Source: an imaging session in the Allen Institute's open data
# A motor cortex neuron that found its cue, then began to ignore it

For fourteen minutes, one neuron in a mouse's motor cortex earned the animal's water. Its activity drove a spout towards the mouth. The amount of activity needed for one drop was raised in four steps, until this price stood at 13.5 times its starting value. One might expect the neuron to work harder and harder. Its average output was in fact as high in the first ten trials as at any later price.

What changed most was timing. For about forty trials the neuron usually burst promptly when a trial began. By the highest price it still burst about as strongly, but mostly at other moments. Its bursts belonged to surges that drew on more than a quarter of the surrounding cells and may accompany attempts to get water. The session shows a cue gaining and then largely losing its hold on an activity pattern the cortex already had.

## The circuit and the task

The cells lie 150 micrometres deep in primary motor cortex, in the upper part of layer 2/3. Excitatory neurons in this layer combine input from sensory cortex, frontal cortex and thalamus, excite one another, and drive the deeper neurons that send commands to the brainstem and spinal cord. In this six-month-old, water-restricted male mouse they made the calcium indicator jGCaMP8s, which brightens when a cell fires. A two-photon microscope followed 352 of them in one plane at 58 frames per second. Activity is given below as percent brightening over a cell's baseline. The neuropil, the mesh of axons and dendrites between the cell bodies, gives a pooled measure of local activity.

One cell, the conditioned neuron, controlled the spout. Each trial began with a cue: the spout withdrew and, 0.2 seconds later, a tone sounded. The brighter the neuron, the faster the spout came back, after an equipment delay of about half a second. If it arrived within ten seconds, a lick released water. The mouse succeeded on 70 of 82 trials. The same cells were followed at rest for about 3 minutes before the task and 21 minutes after it. Optical stimulation, not examined here, preceded the first rest and followed the second.

Daie and colleagues (2026, bioRxiv preprint) found that mice learn this kind of task within minutes. They chose a new conditioned neuron each day, favouring very active cells with weak cue responses. Its response grew on average 2.2-fold by trial 40, while most of its neighbours changed little. This mouse's training history is not recorded, but it won its first twelve trials and probably knew the task. Its head was fixed and its body rested in a tube. No running, pupil or body movement measurements were available, so licks are the only direct evidence of what it did.

## The neuron's output tripled at once, then stayed flat

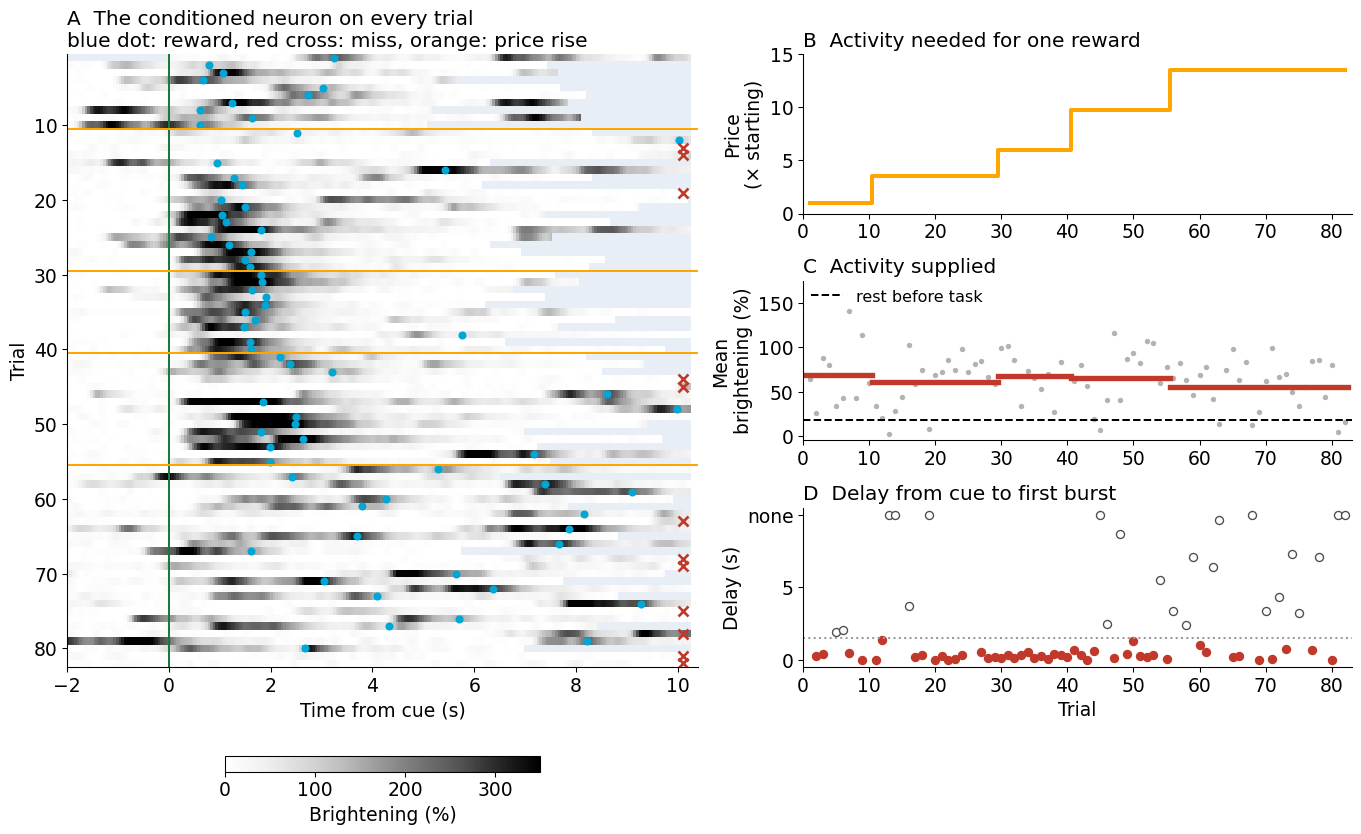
At rest before the task, the conditioned neuron averaged 18% brightening and made about 3 bursts per minute, a burst being an episode in which its brightness at least doubled. In the task it averaged 61% and made about 9 bursts per minute. No other cell gained as much, and the typical cell's average did not change.

The whole increase was there from the start. The price rose to 3.5, 6, 9.75 and 13.5 times its first value at about trials 11, 30, 41 and 56. Over the five settings the neuron averaged 69%, 61%, 67%, 65% and 55% (panels B and C). The bursts that won rewards did grow modestly over the first 55 trials (rank correlation 0.31, p = 0.03), but they showed no reliable trend over the whole session.

The mouse coped because it began with a large surplus. Early bursts exceeded what the spout's top speed could use, so the activity actually spent per drop rose only about sevenfold. At the first price, 98% of the session's bursts were big enough to bring the spout all the way in. At the last price, 49% still were. Allowed the full ten seconds, the activity following the first ten cues would have won about nine rewards even at the final price. Most trials could therefore be won without more total activity, which may be why none appeared. The neuron or its indicator may also have been near a ceiling.

## Bursts locked to the cue, then came loose

In the first 16 trials, bursts were scattered. Of the cues that found the neuron quiet, 6 of 11 were answered by a burst within 1.5 seconds (filled dots in panel D). From trial 17 to trial 55, 32 of 37 were answered, or 86%, where chance would give 36%. These bursts began a median of 0.27 seconds after the tone and form the dark column in panel A. The neuron's average response to the cue tripled, resembling the published learning effect, but mainly because existing activity moved to the useful moment. This improvement rests on few early trials and a boundary chosen by eye.

The loss was clearer. At the final price only 9 of 22 cues were answered (41%; p = 0.0004 against the middle period), no longer reliably above chance. The median delay to the first burst grew from 0.3 to 3.3 seconds. On successful trials the spout took 5.3 seconds to arrive instead of 1.7, and the mouse missed 7 of 27 trials. Price and timing compounded each other, and neither alone explains this slowing. The well-timed activity of the middle period would have met the final price in 2.3 seconds, and the late activity would have met the middle prices in about 3.

The neuron was not exhausted, and the mouse still wanted water. Rewarded bursts peaked at 309% late in the session and 323% in the middle, although bursts that promptly followed a cue had shrunk by about a quarter. The tongue met the arriving spout within about 0.1 seconds in both periods, while licks per reward slipped from nine to seven.

One guess is that a prompt burst was reinforced while it nearly always paid, and weakened once a single burst often fell short. But price rose only with time, and the decline began before the last rise: 24 of 25 cues were answered in trials 17 to 43, but only 8 of 12 in trials 44 to 55. Even at the final price, eight of the nine answered cues ended in water. Fading thirst or alertness could also explain the loss. In other tasks, mice drift into spells of ignoring stimuli as their arousal changes (Hulsey and colleagues, 2024, Cell Reports).

## Bursts belong to a surge that the cortex also makes at rest

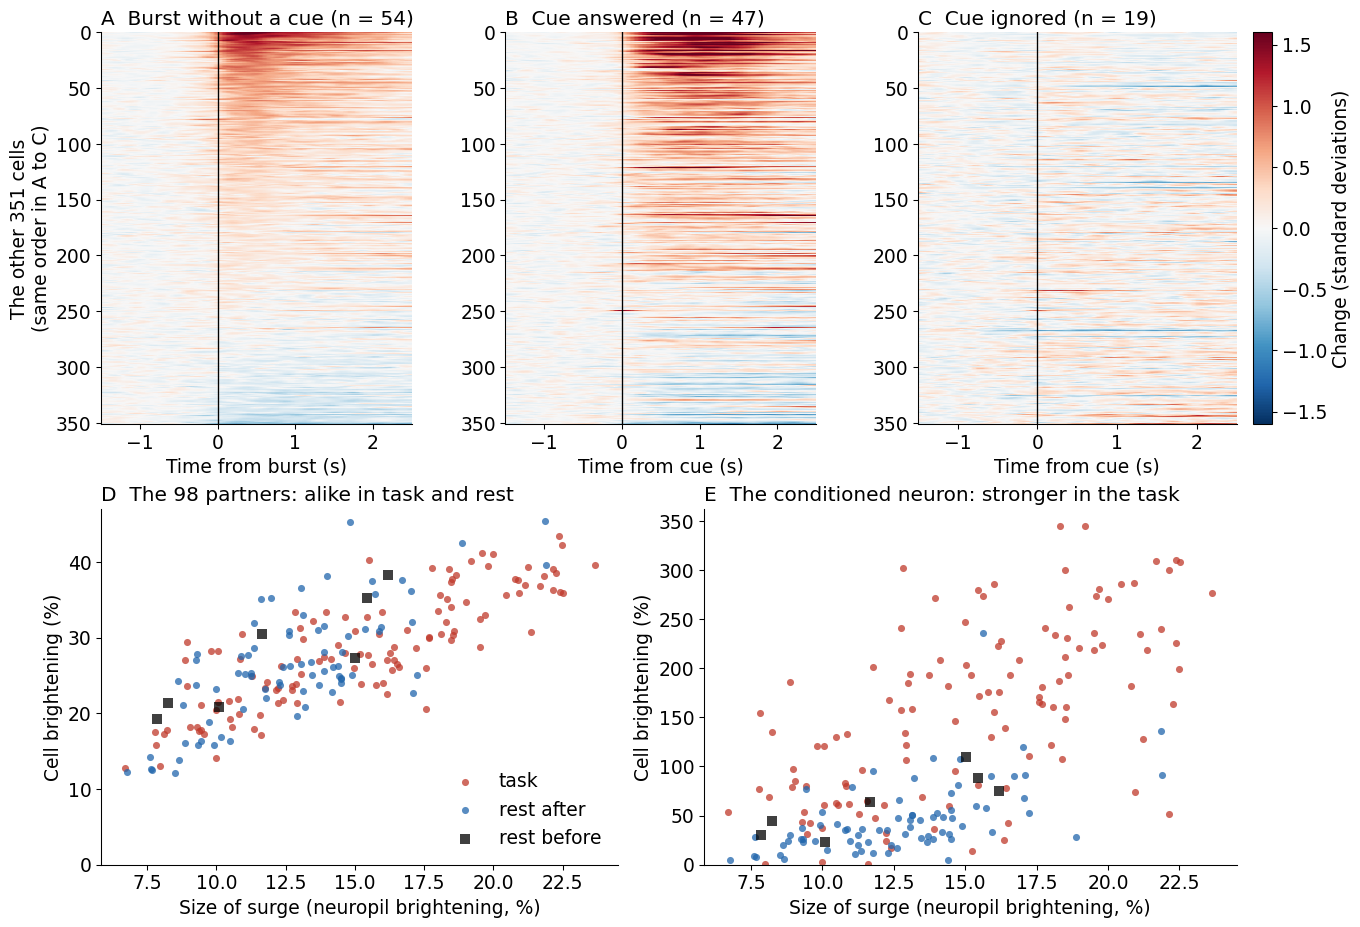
When the conditioned neuron burst, the neuropil across the whole field brightened by about 14%, and 98 of the other 351 cells (28%) became more active on average (panel A). Call these cells its partners. The count is cautious, because it removes neuropil light in full; a more usual allowance gives 189, and chance would give about two. The other cells together predicted 79% of the variance in the conditioned neuron's activity in held-out stretches of the task. They still predicted 73% without its ten closest companions, so the link does not rest on a few cells or on fragments of the same neuron.

The conditioned neuron rises with the crowd. Timed from the surge itself, about half its partners were ahead of it. In uncued bursts, the neuropil reached half its rise 0.1 to 0.2 seconds before the neuron did, but it led the typical partner by as much. Axons and dendrites may be active first, or their calcium signals may simply be faster. Uncued and cued surges recruited nearly the same cells (pattern correlation 0.81, against 0.86 between two halves of the cued surges).

This grouping was there before the first trial. Cells that fluctuated with the conditioned neuron during the earlier rest tended to do so in the task (correlation across cells 0.69) and in the later rest (0.75). Surges came more often in the task, at about 9 per minute against 2 before and 4 after.

Any one surge was fairly sparse. About 44 cells produced a clear calcium transient, compared with 11 in an equally long quiet period, and a typical partner did so in only about a quarter of surges. Over the task, the median cell made 1.4 clear transients per minute, typically about 70% high and 0.6 seconds wide. The busiest tenth of the cells made 37% of all transients, and the conditioned neuron was the busiest of all.

The likely source is a shared input that accompanies movement or sudden arousal, amplified by local excitation. Movement-related activity is known to be widespread in the mouse brain and especially strong in motor regions (Wang and colleagues, 2025, Nature Neuroscience).

## An ignored cue leaves almost no mark on these cells

If this patch of cortex held a robust sensory copy of the cue, some cells should respond whether or not a burst followed. Hardly any did (panels B and C). Across 19 ignored cues, those followed by no burst for at least 2.5 seconds, only 7 cells responded detectably. The same number of answered cues revealed about 100, with the usual neuropil allowance. The partners, as expected, brightened by 22% after answered cues and by 0.3% after ignored ones. The neuropil still flickered by about 3.5%, so some signal may have arrived without recruiting cell bodies.

The late decline was shared by the circuit: 92% of the partners lost cue response along with the conditioned neuron. Yet when a late cue was answered, their response was close to its earlier size (19% against 24%). What mostly fell was the chance that a surge would start.

That chance was related to the time since the last reward. After a successful trial, cues arriving more than six seconds after the water were answered 24 times out of 25. Those arriving within five seconds were answered 7 times out of 18. This matters because the apparatus waited for the neuron to fall quiet before starting a trial, and as the price rose it accepted a brighter neuron as quiet. At the final price the median pause shrank from 6.5 to 4.9 seconds. Late cues may have found the mouse unready, although it had typically stopped licking over three seconds earlier.

This is probably not the whole account. Most short pauses came late, and within the early, middle and late periods the relation was uncertain (p from 0.01 to 0.26, depending on the shape assumed). Pause length explained at most about half of the late decline. Cues that followed a miss, long after any water, were answered just 2 times out of 7. The best guess is a gate that depends on readiness and lies upstream of these cells.

## The task favours the conditioned neuron within the surge

The conditioned neuron joined surges far more strongly in the task than at rest (panels D and E). Its partners brightened by almost the same average amount per surge before, during and after the task: 28%, 28% and 26%. The conditioned neuron brightened by 62%, 156% and 46%. It went from the eleventh strongest participant at rest to the strongest. Surges were somewhat larger in the task, but the advantage held among surges of similar size, and a general rise in arousal should have lifted the partners too.

Eight other cells also at least doubled their brightening per surge in the task, and thirteen fell to half or less. The conditioned neuron's absolute gain was nonetheless three times that of any other cell.

The advantage was already present in the first ten trials, at 143%, and absent in the first three minutes of the later rest. Seventy rewards left no visible lasting gain. The earlier rest, however, held only seven surges. During the later one the neuron's baseline dimmed, eventually by about 30%, perhaps because the focus drifted, and this could hide a small lasting change.

So quick and reversible an advantage suggests an input that is engaged while the mouse works for water, perhaps with a movement it seldom makes at rest. It looks less like synapses strengthening gradually over these trials. The cell may also have been chosen for being very active in an earlier day's task. Daie and colleagues did find changes in local connectivity with learning, and nothing here tests those connections.

## Bursts accompany dry licks, and other cells take over for drinking

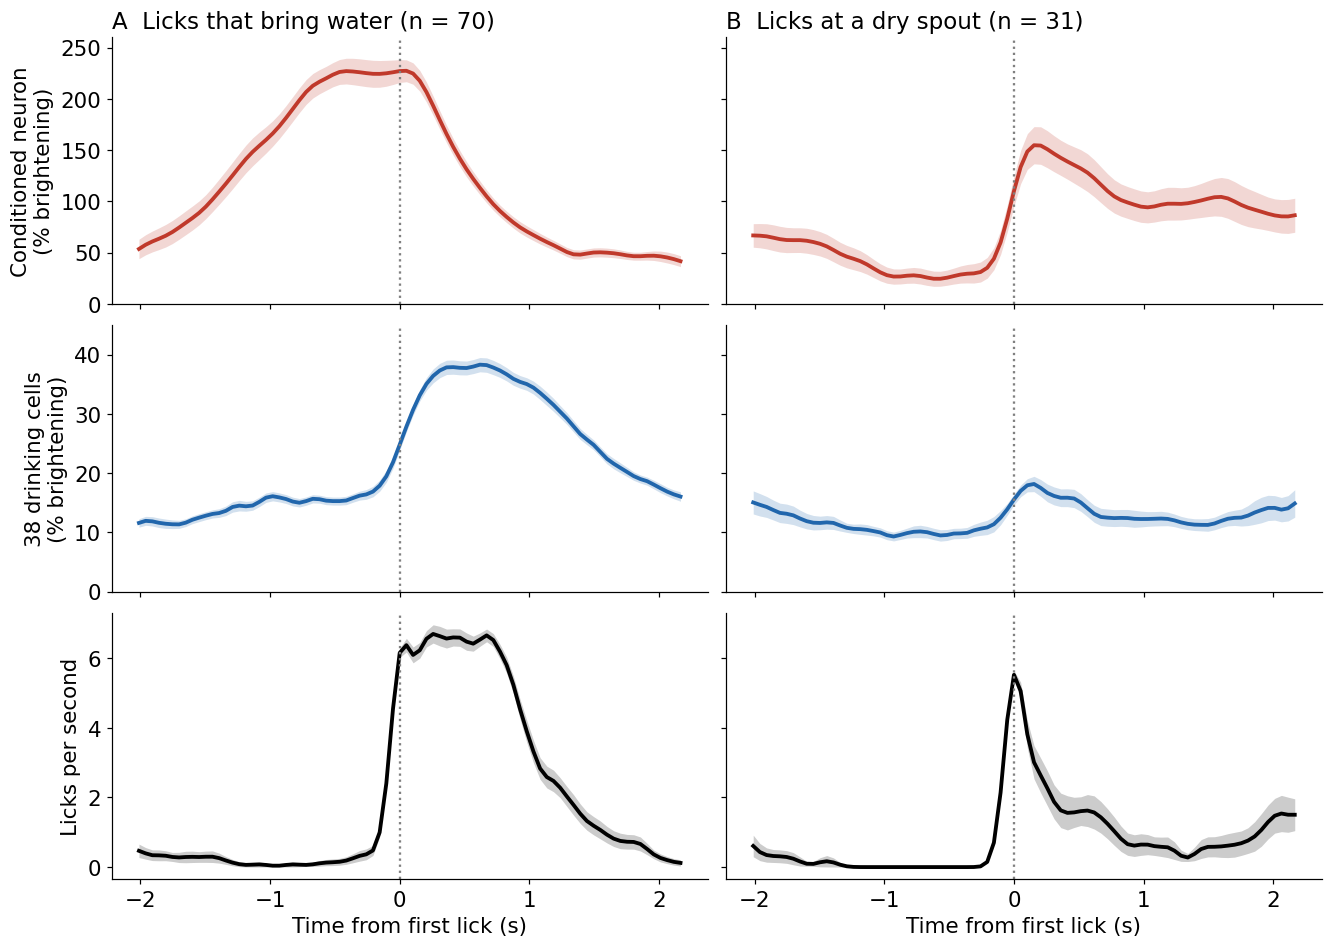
Licks hint at what the surge is for. After a reward the spout stayed within reach, and the mouse made 31 bouts of licking that released no water. In 20 of them the conditioned neuron began a burst within half a second, typically just before the tongue touched (panel B). Nine of these came in the long pause after the first reward; thereafter the count was 11 of 22. Of 40 bursts made while the dry spout was within reach, 65% coincided with a lick, against 19% expected by chance.

Yet the neuron does not simply track licking. When water came and the tongue worked at about seven licks per second, it fell from 227% to 69% within a second (panel A). Two thirds of its partners fell too. As the price rose, the time from burst onset to water stretched from 0.9 to 2.0 seconds, and the fall stayed tied to the water. Some of this is built in, since only an active neuron can bring the spout. But on expensive trials the neuron lost only a quarter of its signal after the moment when a cheaper reward would have come, and 70% after the real one.

As the surge ended, 38 cells (11%) switched on. Only nine of them were partners. Their peaks were spread from about 0.2 to 1.2 seconds after the first lick, spanning the drinking bout. Cells picked on half the rewards responded on 34 of the other 35. They rose by 21% with water and by 4% with dry licks. Dry bouts were much shorter, however, and the longer ones gave 9%, so these cells could reflect sustained licking or swallowing as well as reward itself. Reward-related activity in motor cortex is known from other work (Lee and colleagues, 2022, eLife).

The simplest reading is that the mouse works the interface by trying to get at the spout, with its tongue and perhaps its whole body. The conditioned neuron would take part in that attempt, and drinking would replace it with a different motor programme. This remains an inference, because licks at a distant spout could not be detected.

## Twelve quiet cells wake together in rare, long episodes

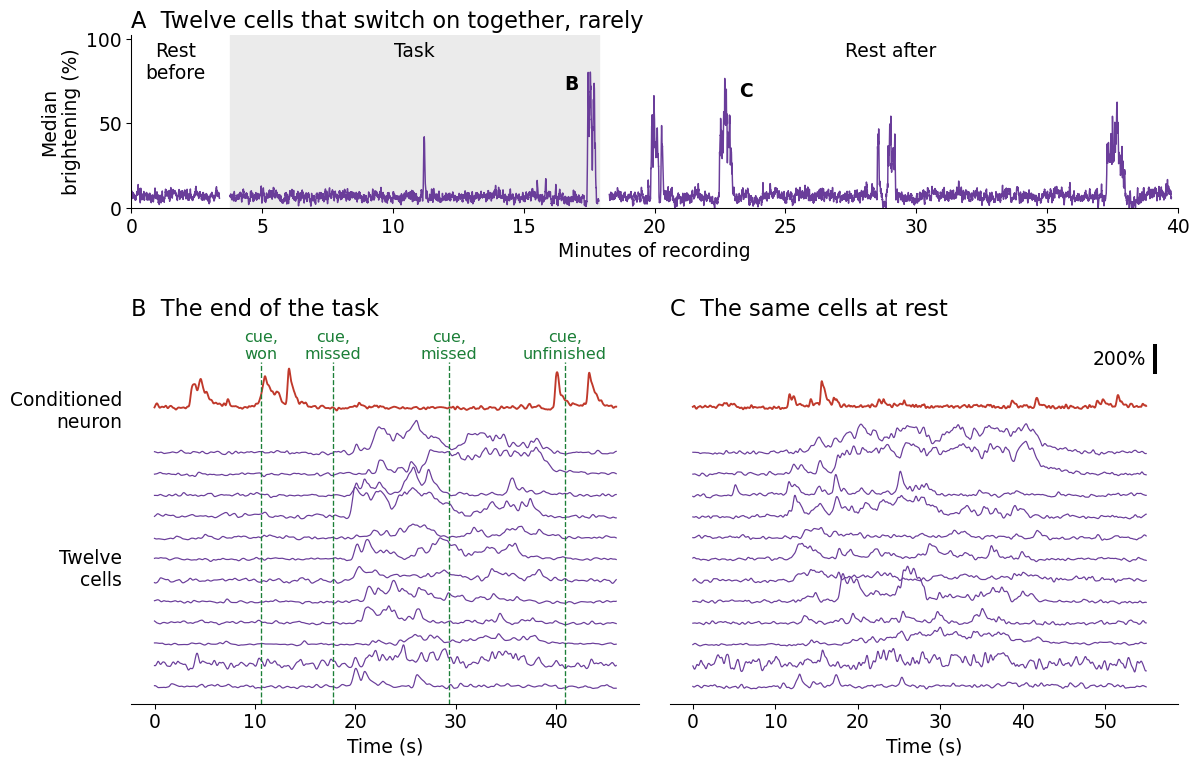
During the last two full trials, both missed, twelve cells became active together for 19 seconds. The conditioned neuron stayed silent throughout, even when a new cue sounded (panel B). The twelve had come on together only once before, for four seconds, and otherwise made a median of 0.6 transients per minute. One was a partner, and none was a drinking cell.

The group returned five times in the later rest, for 4 to 38 seconds at a time, filling about a tenth of that period (panels A and C). The pattern across all cells closely matched the episode in the task (correlation 0.81). A shift of the brain under the microscope is an unlikely cause. The cells brightened by about 40% while the neuropil around them changed by 1% on average, and each followed its own time course within an episode (median pairwise correlation 0.1 or less).

These cells do not seem to silence the conditioned neuron directly. It burst strongly at the end of their first short episode and kept its usual low activity during the resting ones. More probably they belong to another behaviour. Grooming would fit bouts of this length, but that is a guess. Whatever the behaviour, cells that look nearly silent through eighty trials can be vigorous members of another ensemble.

## What this session adds

In this one mouse, control of a single neuron had two separable parts. One was how strongly the neuron joined a shared surge, which was high from the first trials and stayed high until the task ended. The other was whether the cue launched that surge, which improved and then deteriorated within minutes and, together with the higher price, tripled the wait for water. Lowering the price again while holding the pause between trials fixed would show whether the cue lost its hold because of poor returns, hurried trials or a mouse that had had nearly enough.

